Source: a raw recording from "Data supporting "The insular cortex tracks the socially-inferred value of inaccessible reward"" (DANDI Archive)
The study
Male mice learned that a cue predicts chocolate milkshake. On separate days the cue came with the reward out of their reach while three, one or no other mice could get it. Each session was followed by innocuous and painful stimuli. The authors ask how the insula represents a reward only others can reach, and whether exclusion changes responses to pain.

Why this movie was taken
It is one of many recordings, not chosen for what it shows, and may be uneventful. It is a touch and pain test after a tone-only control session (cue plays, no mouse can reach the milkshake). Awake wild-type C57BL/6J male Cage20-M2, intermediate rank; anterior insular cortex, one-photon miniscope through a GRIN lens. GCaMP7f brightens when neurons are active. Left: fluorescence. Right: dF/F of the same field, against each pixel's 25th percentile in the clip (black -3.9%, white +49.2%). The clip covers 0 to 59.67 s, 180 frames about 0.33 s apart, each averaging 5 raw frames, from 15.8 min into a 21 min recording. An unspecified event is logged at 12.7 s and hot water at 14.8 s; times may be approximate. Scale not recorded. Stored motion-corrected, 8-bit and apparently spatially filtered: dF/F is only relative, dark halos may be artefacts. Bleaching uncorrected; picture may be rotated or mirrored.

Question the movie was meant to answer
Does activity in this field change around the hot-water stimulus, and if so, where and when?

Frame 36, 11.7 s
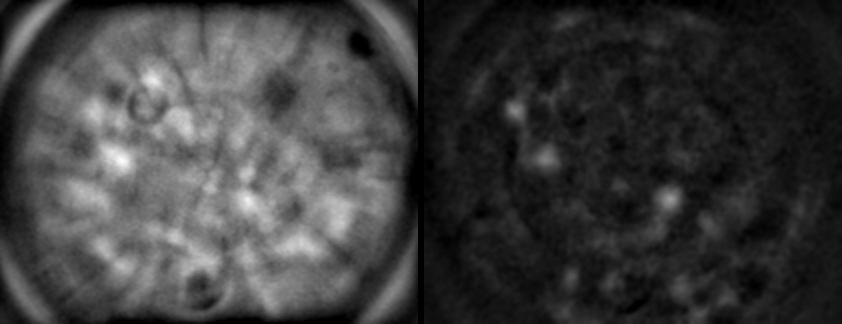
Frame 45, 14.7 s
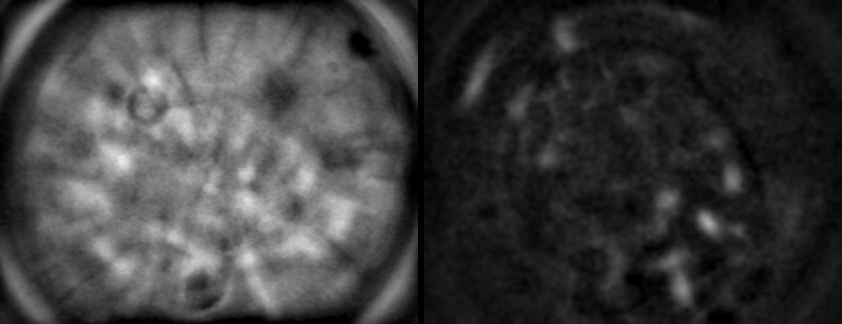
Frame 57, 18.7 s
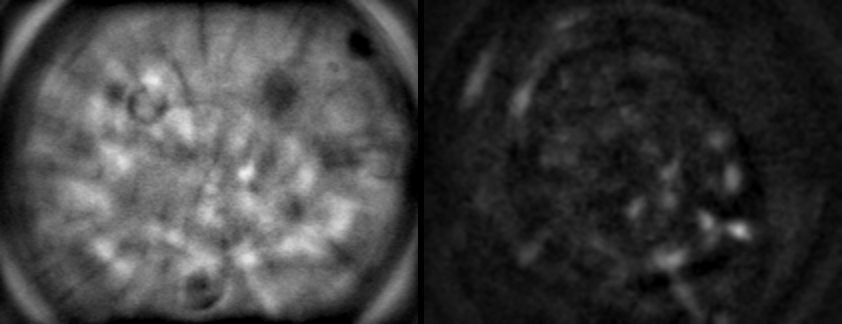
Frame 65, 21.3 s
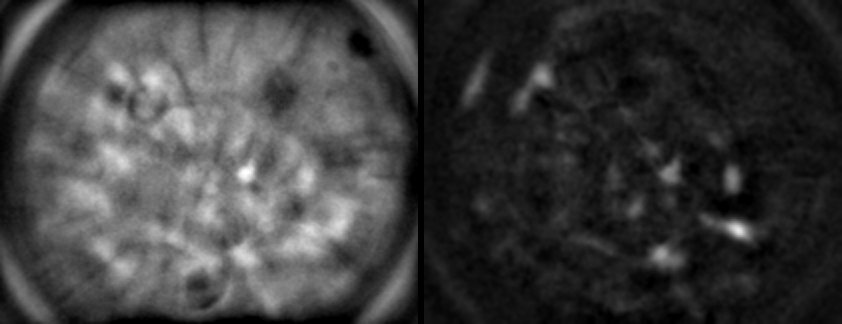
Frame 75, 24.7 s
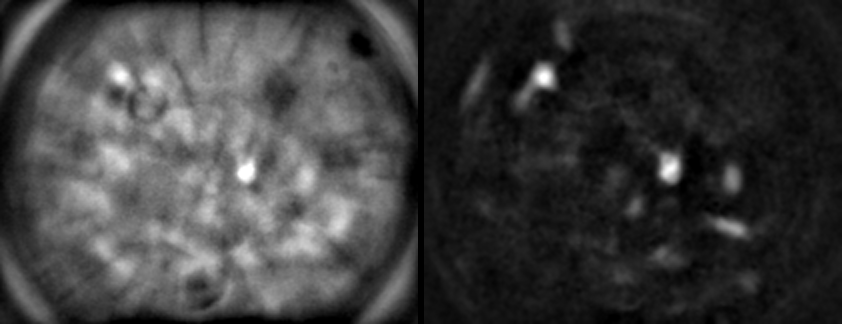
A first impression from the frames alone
Candidate heat-responsive neuron with a small early and a larger delayed phase. Seen: the source rises at 15.0-16.0 s, just after the logged hot water (14.8 s), fades until about 20.5 s, then rises at the same spot to a plateau near 23-24 s that is much larger than the first response. Inference: the early phase could follow ascending nociceptive input, and the late phase could reflect slower pain-state, licking or arousal input, or unrelated firing. The late phase is larger, so a short post-stimulus window would miss most of this cell's activity. A close neighbour joins from about 23.3 s and could inflate the late phase. One trial at approximate timing cannot decide.

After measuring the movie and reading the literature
Two bursts in one cell, heat link untested
One cell in the mouse insula lit up as hot water was logged and more strongly six seconds later, but on another day what is very probably the same cell began similar bursts before two logged touches and once with nothing logged, so this single hot-water trial cannot show that it responds to heat.

What could not be tested comes first: this is one cell at one hot-water trial, without behaviour, and its other hot-water trials were not available. Whether it responds to heat is undecided.

What is seen is sound. A pointed neuron is quiet before 14.67 s, rises within the frame containing the logged 14.8 s to about 20% dF/F at 16.0 s, declines to 11% and rises again from about 20.7-21 s to 47.5% at 23.3 s. Footprints of the two rises correlate at 0.93; the upper neighbour starts only at 23.3 s. The fade, tau roughly 9 s, is probably indicator decay between two bursts, and the second is a peak rather than a plateau. Five-frame averaging limits timing to a third of a second; display clipping at the second peak makes the amplitude ratio a lower bound; neither created the bursts. A one-minute excerpt picked around the stimulus, and a cell picked after viewing, can create the apparent link.

In this field there is no sign of a wider response: 3 onsets in the following second against 2.7 expected, over 72 sources. This cell is the only clean early riser, where random moments give 1.6, and one two-phase cell is ordinary (fraction 0.43). These tests are weak against sparse responses.

The same mouse's exclusion-day movie holds very probably the same cell: 3 of 3 surrounding patches give the same shift, and its footprint matches at 0.93-0.96 in 3 of 3 bursts. It starts before 2 of 2 logged touches, about 1.4-2 s and 2.7-3.6 s early, and bursts once at about 33 s with nothing logged. Such stepped bursts need no heat.

Some measurements go the other way. The cell's onsets lie closer to logged events than circular shifts predict in several post hoc windows (p = 0.021-0.055), though not in the strictly post-stimulus ones (0.32-0.54). That favours handling, approach or arousal over wholly unrelated firing, and with approximate event times a true response is not excluded. In another mouse's hot-water clip, early risers (6 vs 1.63, fraction 0.01) and two-phase cells (3 vs 0.56, 0.05) were in excess; a third mouse's hot-water clip showed neither. The touch clip of this mouse was borderline (0.06). My first statement that no movie showed an excess was wrong.

The nearest paper is the source preprint, which averages over trials with 5 and 15 s windows; no passage read describes this pattern. Spontaneous firing beside noxious responses is known in cingulate cortex and sustained warm responses in posterior insula. Nothing new is established; the most likely account is ordinary or peri-trial bursting that coincided once with hot water.

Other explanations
1. Early burst evoked by hot water, late burst unrelated (about 15%). For: onset 14.67-15.0 s, one trial; early excess in rec_16210699. Against: bursts in the same cell before or without touch; no field excess here.
2. Both bursts evoked, the late one from pain state, licking or arousal (about 7%). For: same cell; two-phase excess in rec_16210699 (0.05). Against: a second step also follows at 5.4 and 4.8 s in the 2 touch bursts, which start before a non-heat touch, and there it is smaller than the first (11.9 vs 26.0; 9.6 vs 36.3; the 9.6 is near the display ceiling).
3. Handling/approach/anticipation (about 30%, within the best explanation). For: 3 of 3 events have an onset within 2 s by the a check onset list, except that the onset before 54.0 s is 3.6 s early (its match within 2 s is the 55.2 s step); windows -4 to 0 s p = 0.023, -4 to +1.5 s p = 0.042-0.055, but 0 to 2 s p = 0.36, 0 to 5 s p = 0.32, -0.7 to +0.7 s p = 0.27. All chosen post hoc, uncorrected, 1 of 12 registered cells. Logged times may be approximate, so a real response with a late time stamp cannot be excluded.
4. Neighbour as origin of late phase (<2%): separate footprint, starts 23.3 s.
5. Motion, splice or display artefact (<2%): cell-shaped, both panels, decaying, no duplicates. Clipping, spatial filtering and the 25th-percentile baseline alter amplitude and shape, not the existence of the bursts.

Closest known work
PMC12132339 (opened in passages; nearest): same data and cells, trial-averaged aIC responses to hot water. Differs: no single-cell two-phase response in the passages read.
PMC9946826 (opened in passages): posterior insula neurons respond to cool at about 80 ms, to warm at about 320 ms and more sustained. Differs: posterior, repeated innocuous stimuli; no second burst at 6 s in passages read.
PMC5919951 (opened in passages): anterior cingulate L5 neurons show spontaneous transients and immediate noxious-touch responses, integrated over 10 s. Same: spontaneous next to evoked firing, the reading favoured here. Differs: region, mechanical stimuli.
PMC6450685 (opened in passages): microendoscope imaging of amygdala neurons, 55 C water on the hindpaw. Differs: region.
PMC9304789, PMC13748434: search hits, not opened.
Left as new: nothing established; only an untested lead on peri-trial firing in one cell.

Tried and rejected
Could not be run: this cell at the other hot-water, touch and pinprick trials; licking/withdrawal scoring; shuffles over the full recording. These are the decisive tests.
Corrected from my first version: "0 of 5 movies shows more two-phase cells" was wrong, because a check gave only the chance of at least one cell. With the chance of at least the observed count and pseudo-times near the event excluded: rec_16210699 fraction 0.11 / 0.05 / 0.15 at thresholds 6 / 8 / 12%; rec_16210712 0.01 / 0.06 / 1.00; main 0.55 / 0.43 / 0.23; rec_16210705 (hot water) 0.69 / 0.53 / 0.35; rec_16210701 0.56 / 0.44 / 1.00; rec_16210707 0.76 / 1.00 / 1.00. Uncorrected and threshold-dependent.
Also corrected: the second step is not "often larger" (1 of 3).
Early rises at 8%: rec_16210699 6 vs 1.63 (0.01), rec_16210712 4 vs 1.40 (0.10), others 0.35-0.80. Onsets in 0-1 s: rec_16210699 0.01, rec_16210712 0.03, rec_16210707 0.14, rec_16210705 0.23. So early excess in 1 of 3 hot-water clips, not in this one.
Rejected: neighbour as origin. Not found: field-wide response here; the detector finds synthetic responses in 15-20% of cells 90-95% of the time, 10% 68%, 5% 30%.
Baseline floor: the cell's dF/F in rec_16210712 is floor-clipped to 12.6 s; onset was therefore checked in fluorescence.

